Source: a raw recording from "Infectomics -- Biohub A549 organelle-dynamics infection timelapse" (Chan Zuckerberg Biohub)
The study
Live A549 human lung adenocarcinoma cells carrying a fluorescent organelle reporter are imaged in 3D over time on a combined label-free and light-sheet microscope (Mantis), uninfected or infected with a flavivirus. With this marker there are 45 dengue fields in five wells and 9 uninfected fields in one well.

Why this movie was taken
It is one field of the collection, from well B3, dengue virus at MOI 5, and was not chosen for what it shows. Left panel: green, TOMM20 (mitochondria); magenta, pAL40 (viral infection reporter). From general knowledge, not the record, such sensors are anchored in the endoplasmic reticulum and move into the nucleus once the viral protease cuts them. Right panel: label-free phase of the same field, one plane. 67 frames, 30 min apart, 4 h to 37 h after infection, if the archive's 'hours post perturbation' refers to the first frame; 0.227 µm per pixel. Fluorescence is a projection that may miss part of the cells' depth, shown at gamma 0.7 with fixed contrast; the brightest parts can saturate. Bleaching, drift and focus are uncorrected. Fields of one well can overlap.

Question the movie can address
Do the infection reporter, the mitochondria and the cells' shape or number change over the recording, and if so when and in which cells?

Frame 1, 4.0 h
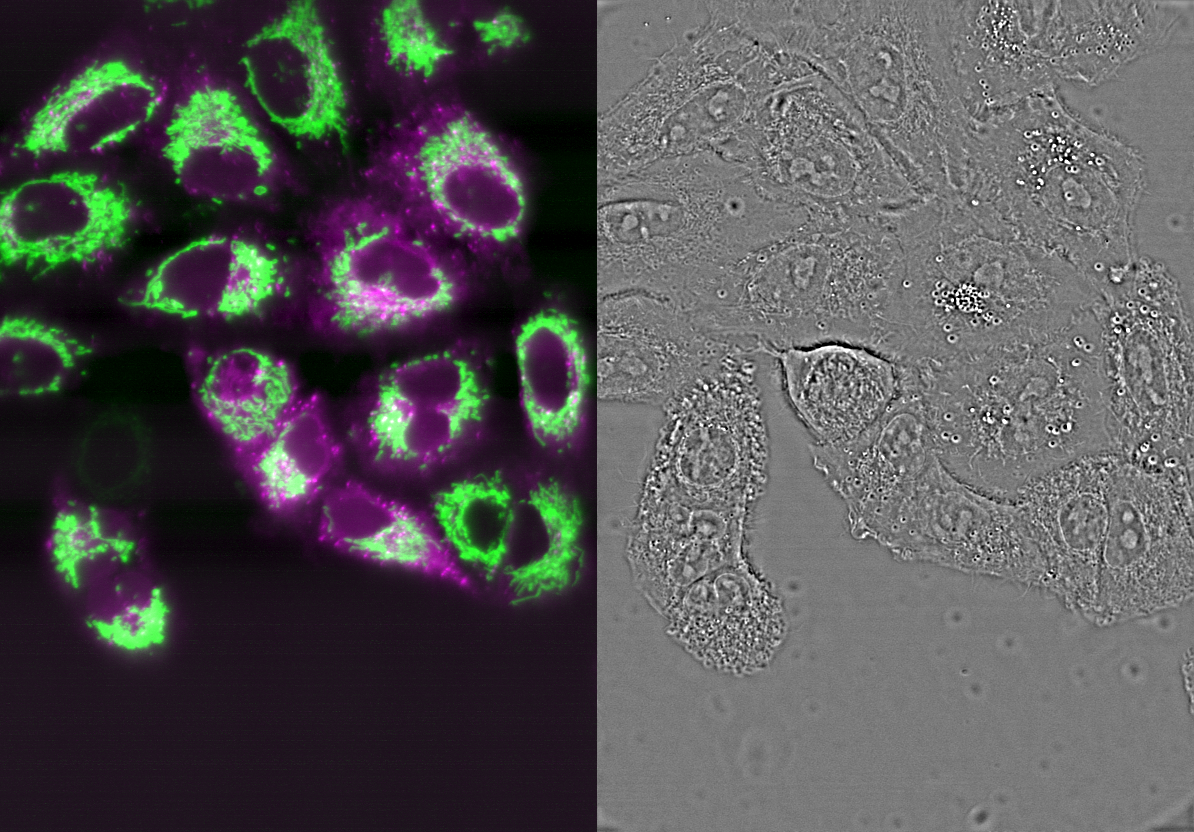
These are A549 cells, a human lung epithelial line, growing as a flat patch with a free edge facing bare substrate. TOMM20, in the outer mitochondrial membrane, outlines each cell's mitochondria. The pAL40 reporter is probably tethered to the endoplasmic reticulum (ER) until dengue's NS2B-NS3 protease cuts it and frees it to enter the nucleus. Dengue enters by endocytosis, translates its genome on the ER and remodels those membranes into replication sites. In other work, protease activity generally becomes detectable many hours after entry, so the recording can test when each cell crosses that point and whether its mitochondria, shape or survival then change.

At 4 h most cells look healthy: they are spread, with clear nucleoli, and their mitochondria form dense networks and threads around the nucleus. Reporter level varies widely between cells. In the strongest expressers it lies mainly around the nucleus and in cytoplasmic puncta, as expected for uncut sensor. Several nuclei carry a dim, diffuse signal, which could be out-of-focus light or baseline leakage, so I would not call it infection yet. One cell at the free edge is compact and thick, and one arm cell has almost no TOMM20 signal, probably from low expression. Some cells hold clusters of refractile droplets or vesicles, which are not specific to infection.

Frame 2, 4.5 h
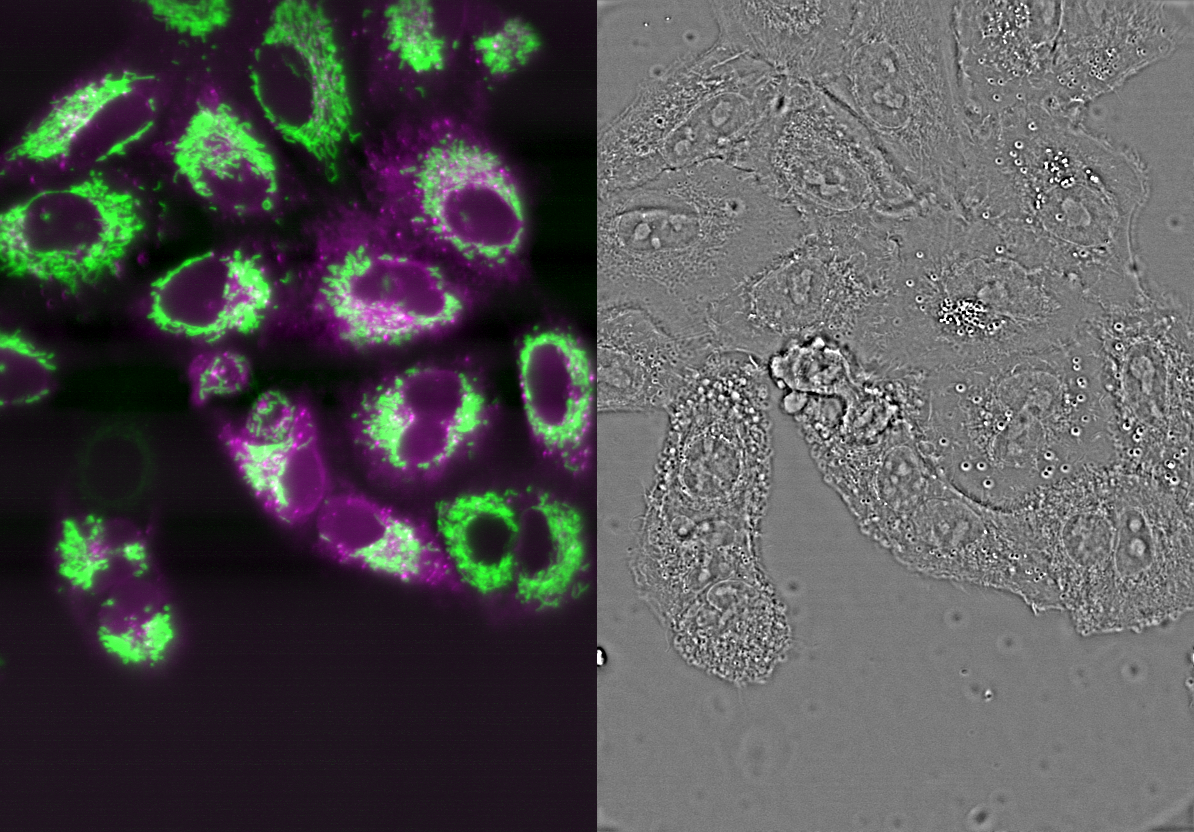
The compact cell at the free edge has most likely divided. Within 30 minutes its single body has become two small, similar-sized ones lying side by side, each with its own set of thread-like mitochondria and some reporter, so both organelle populations were shared out between the daughters. Their lumpy, blebbed surfaces fit late cytokinesis, when the contractile cortex squeezes fluid cytoplasm outward before the daughters flatten. Apoptotic fragmentation would also bleb, but the even split and intact mitochondrial threads argue against it; respreading would settle the matter. The compact shape I noted at 4 h was therefore probably mitotic rounding, not stress or infection.

Elsewhere the mitochondria shift around their nuclei and the cells creep slightly, as in normal motility. The reporter stays mainly cytoplasmic and perinuclear, with nuclei no clearly brighter, so this interval gives no evidence of viral protease activity. A cell at this stage can evidently still complete division in the infected well, though whether this one carries virus is unknown.

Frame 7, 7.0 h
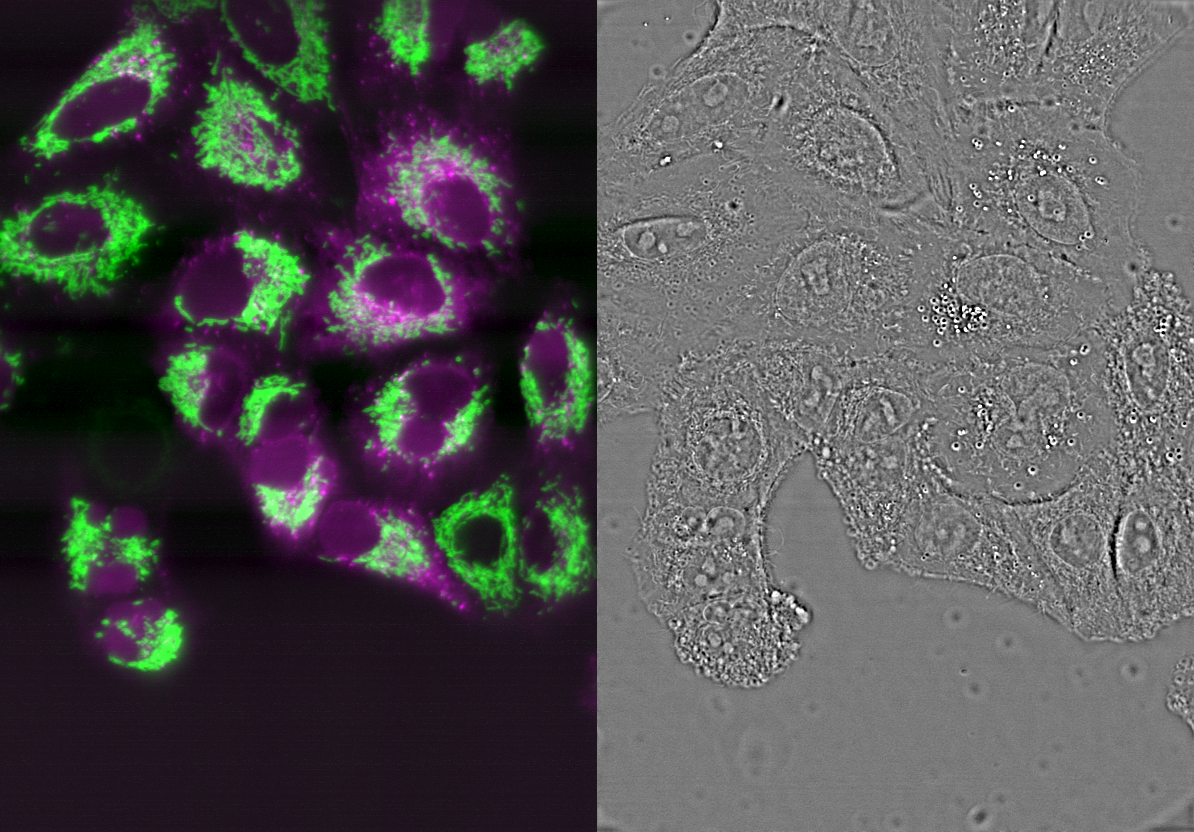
The two daughters have completed division and respread, confirming cytokinesis over apoptosis. Blebbing is gone by 5.0 h, when each already has a distinct nucleus. By 7.0 h both are flat, nucleolated cells filling the junction between the arm and the main patch. Their mitochondria have gone from threads scattered through a small round body to a dense cap on one side of each nucleus, probably gathered along microtubules as the interphase array re-formed.

The undivided cell just above also shifts its mitochondria, from a near-complete ring around the nucleus to mostly one side. The threads persist, so this looks like repositioning rather than fragmentation. At 7.0 h the cell at the arm's tip bulges with small blebs on one flank, which could be protrusive activity, early rounding or stress.

The sensor begins to shift in a few weak expressers. In the arm cells the nuclei brighten from about 6.0 h and by 7.0 h outshine their cytoplasm, and the right-margin cell's nuclear reporter has more than doubled since 4.0 h while its cytoplasm fades. Early protease cutting would do this, though focus could contribute. The notch cell and its edge neighbour keep the dim nuclear signal they had at 4.0 to 4.5 h, and the strong expressers remain perinuclear and punctate.

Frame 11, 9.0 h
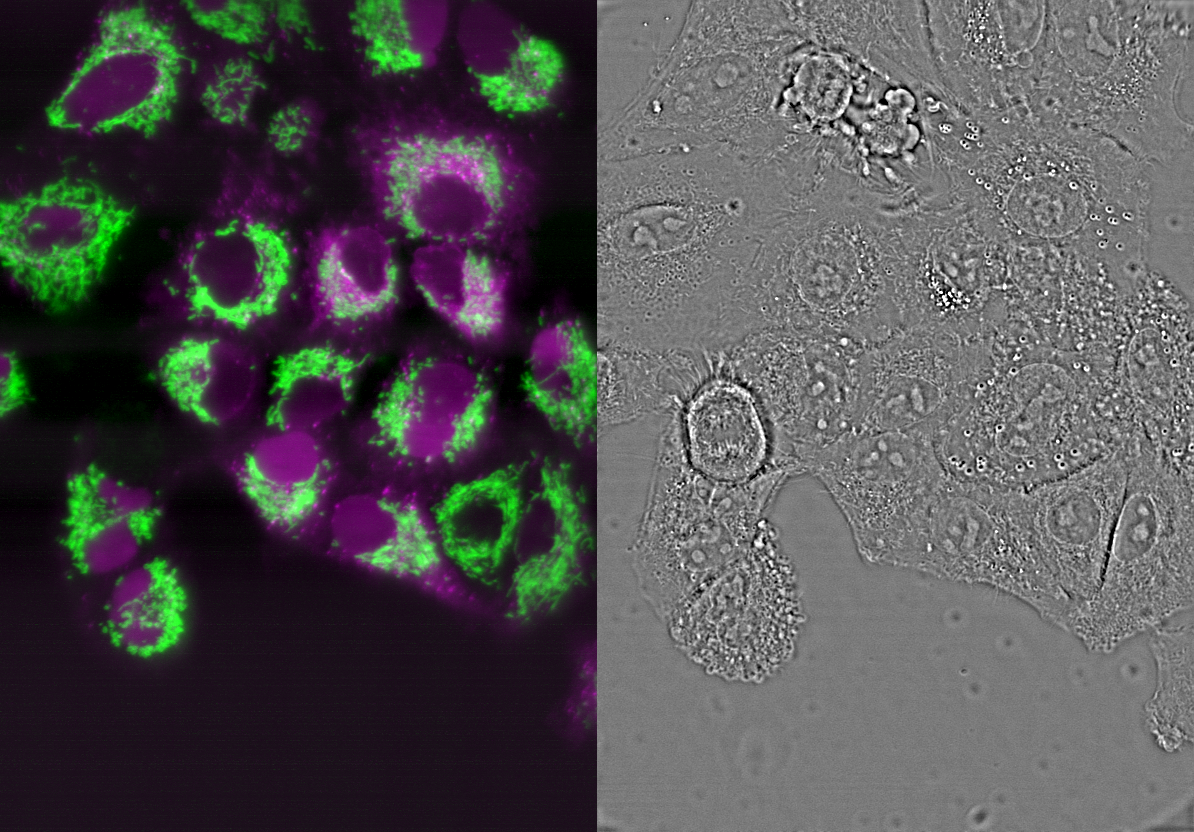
Dividing is the most conspicuous activity now. The strongly reporter-positive cell with the droplet cluster contracts at 7.5 h, its reporter and mitochondria surrounding an empty centre that is probably condensed chromosomes. By 8.0 h it is two daughters, which respread with distinct nuclei by 8.5 to 9.0 h. Both inherit mitochondria and reporter, but most droplets appear to go to one, and their nuclei stay dark. By 9.0 h an upper cell has become two blebbing bodies, each with mitochondria, most likely late cytokinesis again. The TOMM20-poor arm cell rounds up on retraction fibres, probably entering mitosis.

The nuclear shift of the sensor spreads beyond the arm and right-margin cells. At 8.0 h reporter fills the nucleus of a cell at the left and of the upper cell about to divide, and it rises in the cell beside the bare notch until it outshines the cytoplasm by 9.0 h. Cleaved sensor would do this, though focus and nuclear height could contribute; persistence will tell. The mitochondrial ring that had become one-sided partly re-forms, supporting repositioning rather than damage.

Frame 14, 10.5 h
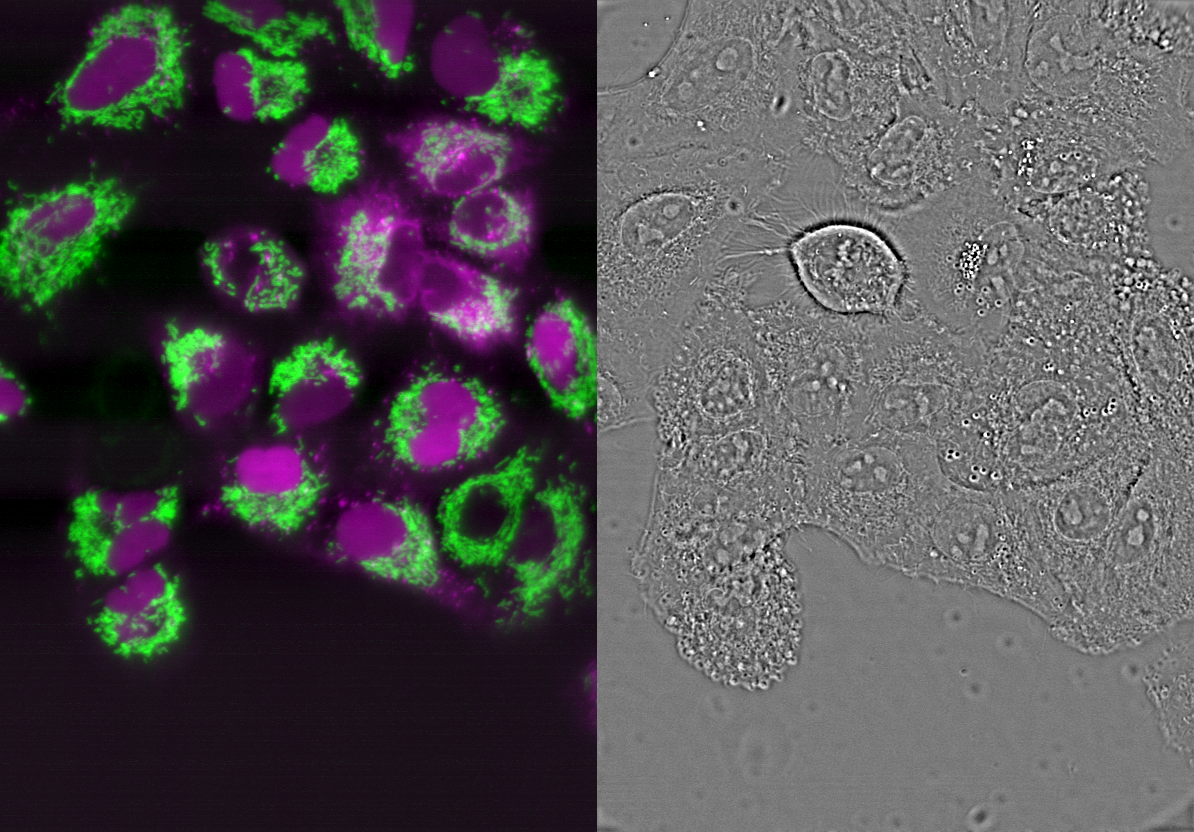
Viral protease activity is now the better explanation for the reporter change, which is widespread. Nuclear signal in the notch cell and the right-margin cell persists and strengthens, and it builds in the large central cell, filling both lobes of a nucleus (or both of two nuclei) that were dark at 4 h. Most other weak or moderate expressers, including the arm cells, also have nuclei brighter than their cytoplasm. Freed sensor accumulating in nuclei would do this; in uninfected fields of the same experiment the sensor stays out of the nuclei throughout, so leakage is unlikely. The strongest expressers keep dark nuclei and bright perinuclear signal, so expression level alone does not explain it. The responding cells still have threadlike mitochondria and are spread, so they show no overt damage.

Division continues alongside. The upper pair respreads, and both daughters show nuclear reporter. The TOMM20-poor cell divides by 9.5 h, confirming mitotic rounding. A strong expresser, still flat at 9.5 h, is a blebbing hourglass by 10.0 h and two daughters by 10.5 h, sharing reporter and mitochondria. The cell with the mitochondrial ring then rounds up on retraction fibres, its mitochondria dispersed into short threads, probably in mitosis.

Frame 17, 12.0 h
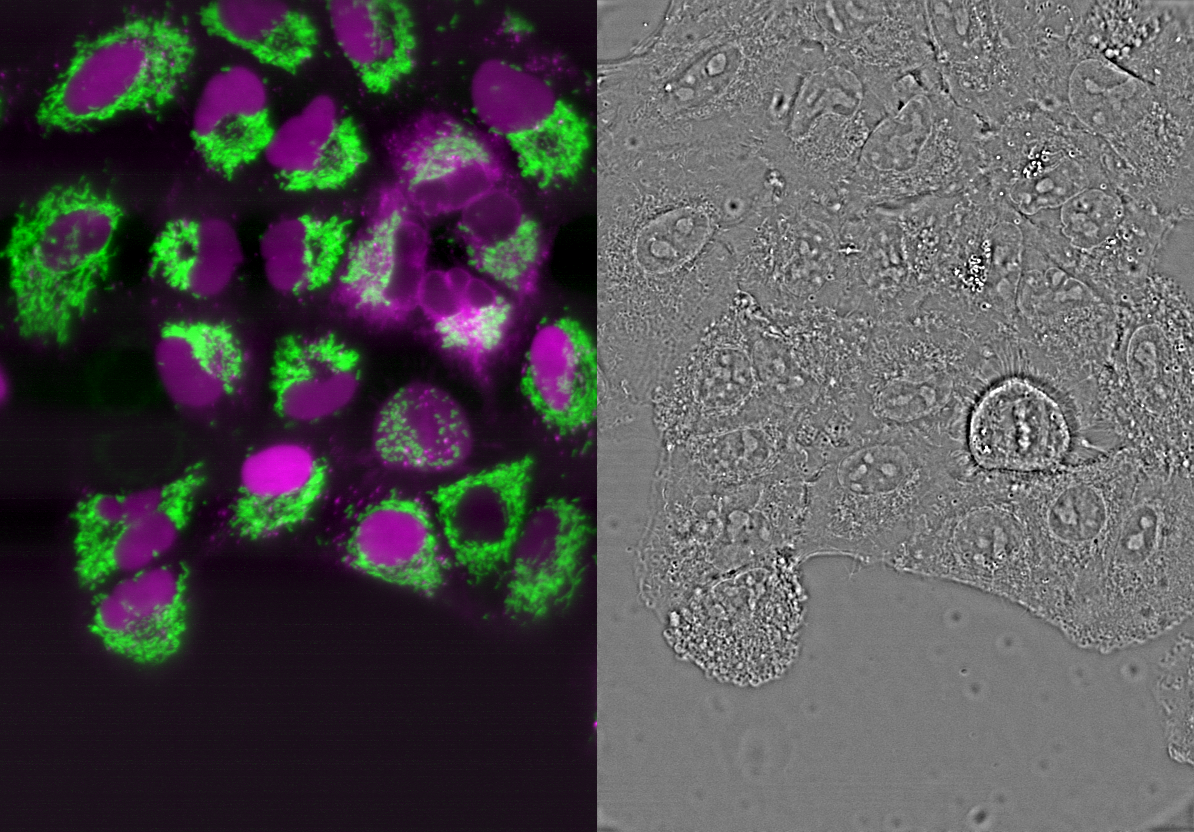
The large central cell, one of the likely protease-positive cells, enters mitosis. At 11.5 h it is still spread, with its nuclear reporter in two nearly separate bodies. By 12.0 h it is round on retraction fibres, with what looks like a metaphase plate, short scattered mitochondria and dim reporter throughout. Breakdown of the nuclear envelope would release soluble, cleaved sensor in this way, so the loss of nuclear signal is not reversal of infection. Presumed protease activity has not blocked mitotic entry.

The former ring cell completes division: blebbing daughters at 11.0 h flatten by 11.5 h, and reporter fills both nuclei by 12.0 h, although the mother's nucleus was hardly brighter than its cytoplasm. Import after the envelopes re-form can only concentrate sensor already cut free, since daughters in uninfected fields keep dim nuclei. The cell is therefore probably protease-positive, though when cutting began is uncertain.

The notch cell's nucleus keeps brightening, and its neighbour along the free edge now clearly follows, both retaining mitochondrial networks. Strong expressers keep dim nuclei with reporter-lined rims, consistent with uncut sensor in the ER-continuous envelope; one has a lobed or fragmented nucleus.

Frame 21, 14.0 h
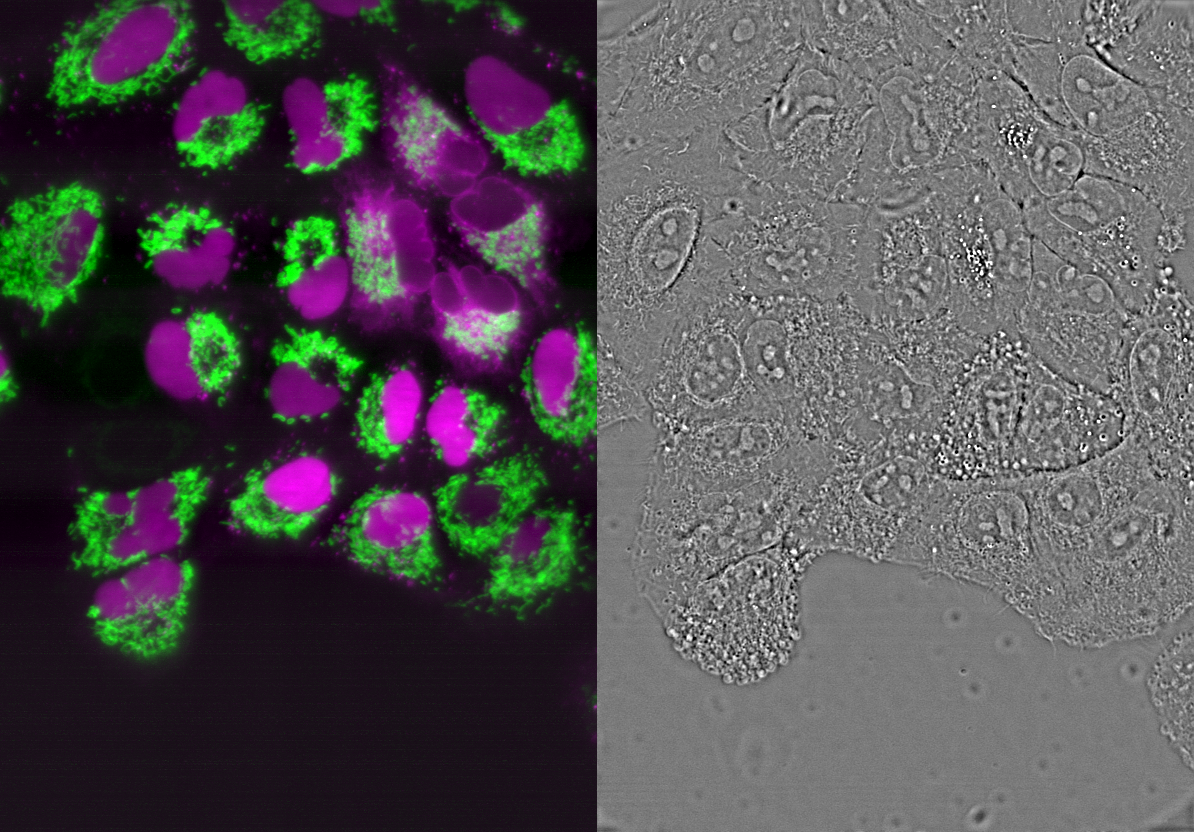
The protease-positive central cell completes mitosis: its metaphase body is two daughters by 12.5 h, so presumed viral activity has not prevented chromosome segregation or cytokinesis. Both nuclei already concentrate reporter at 12.5 h and brighten by about a third more by 14.0 h. Rapid re-import of sensor cleaved before division explains the first step, while packing into small nuclei and fresh cleavage could both add to the rise. Their scattered mitochondrial fragments gather into perinuclear networks, but the cells still have a coarse, vesicle-studded border, so respreading is incomplete.

The notch cell keeps its strong nuclear signal. Its edge neighbour also stays nuclear-positive: mitochondria now lie over part of its nucleus, but the reporter beneath is even and slightly stronger than at 12.0 h. Strong expressers still show reporter-lined nuclear rims and dim interiors.

In several cells the mitochondria surround a clear juxtanuclear zone, possibly the centrosome and Golgi region or virus-remodelled membrane; neither is labelled. I see no cell death.

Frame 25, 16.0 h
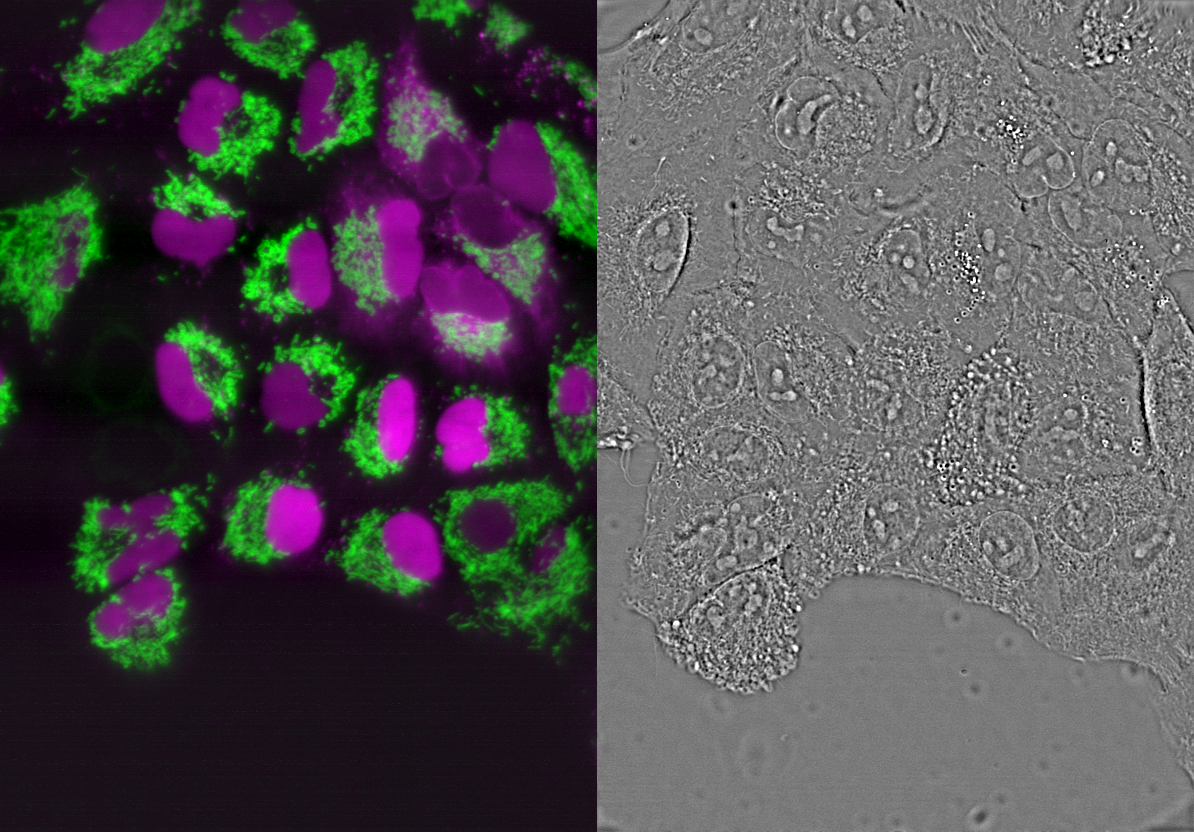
Sensor cleavage now seems to be spreading to the strong expressers. In the leftmost of that cluster, the nuclear interior brightens steadily, by about half over two hours, until its reporter-lined rim no longer stands out, while the surrounding cytoplasmic reporter weakens. This redistribution fits protease releasing ER-anchored sensor better than more expression would. The lower one follows more weakly, while the other two keep dim, rimmed nuclei. These cells hold the most substrate, so an equal protease dose might take longer to show, or their infection may simply lag.

The notch cell's edge neighbour keeps a strong, even nuclear signal, fully exposed as mitochondria clear from over its nucleus by 14.5 to 15.0 h.

Both daughters of the central cell stay strongly nuclear; one flattens while the other keeps its vesicle-studded cytoplasm. The right-margin cell narrows and thickens along one border, possibly from contraction or early rounding. Positive cells retain mitochondrial networks, and no cell divides or dies.

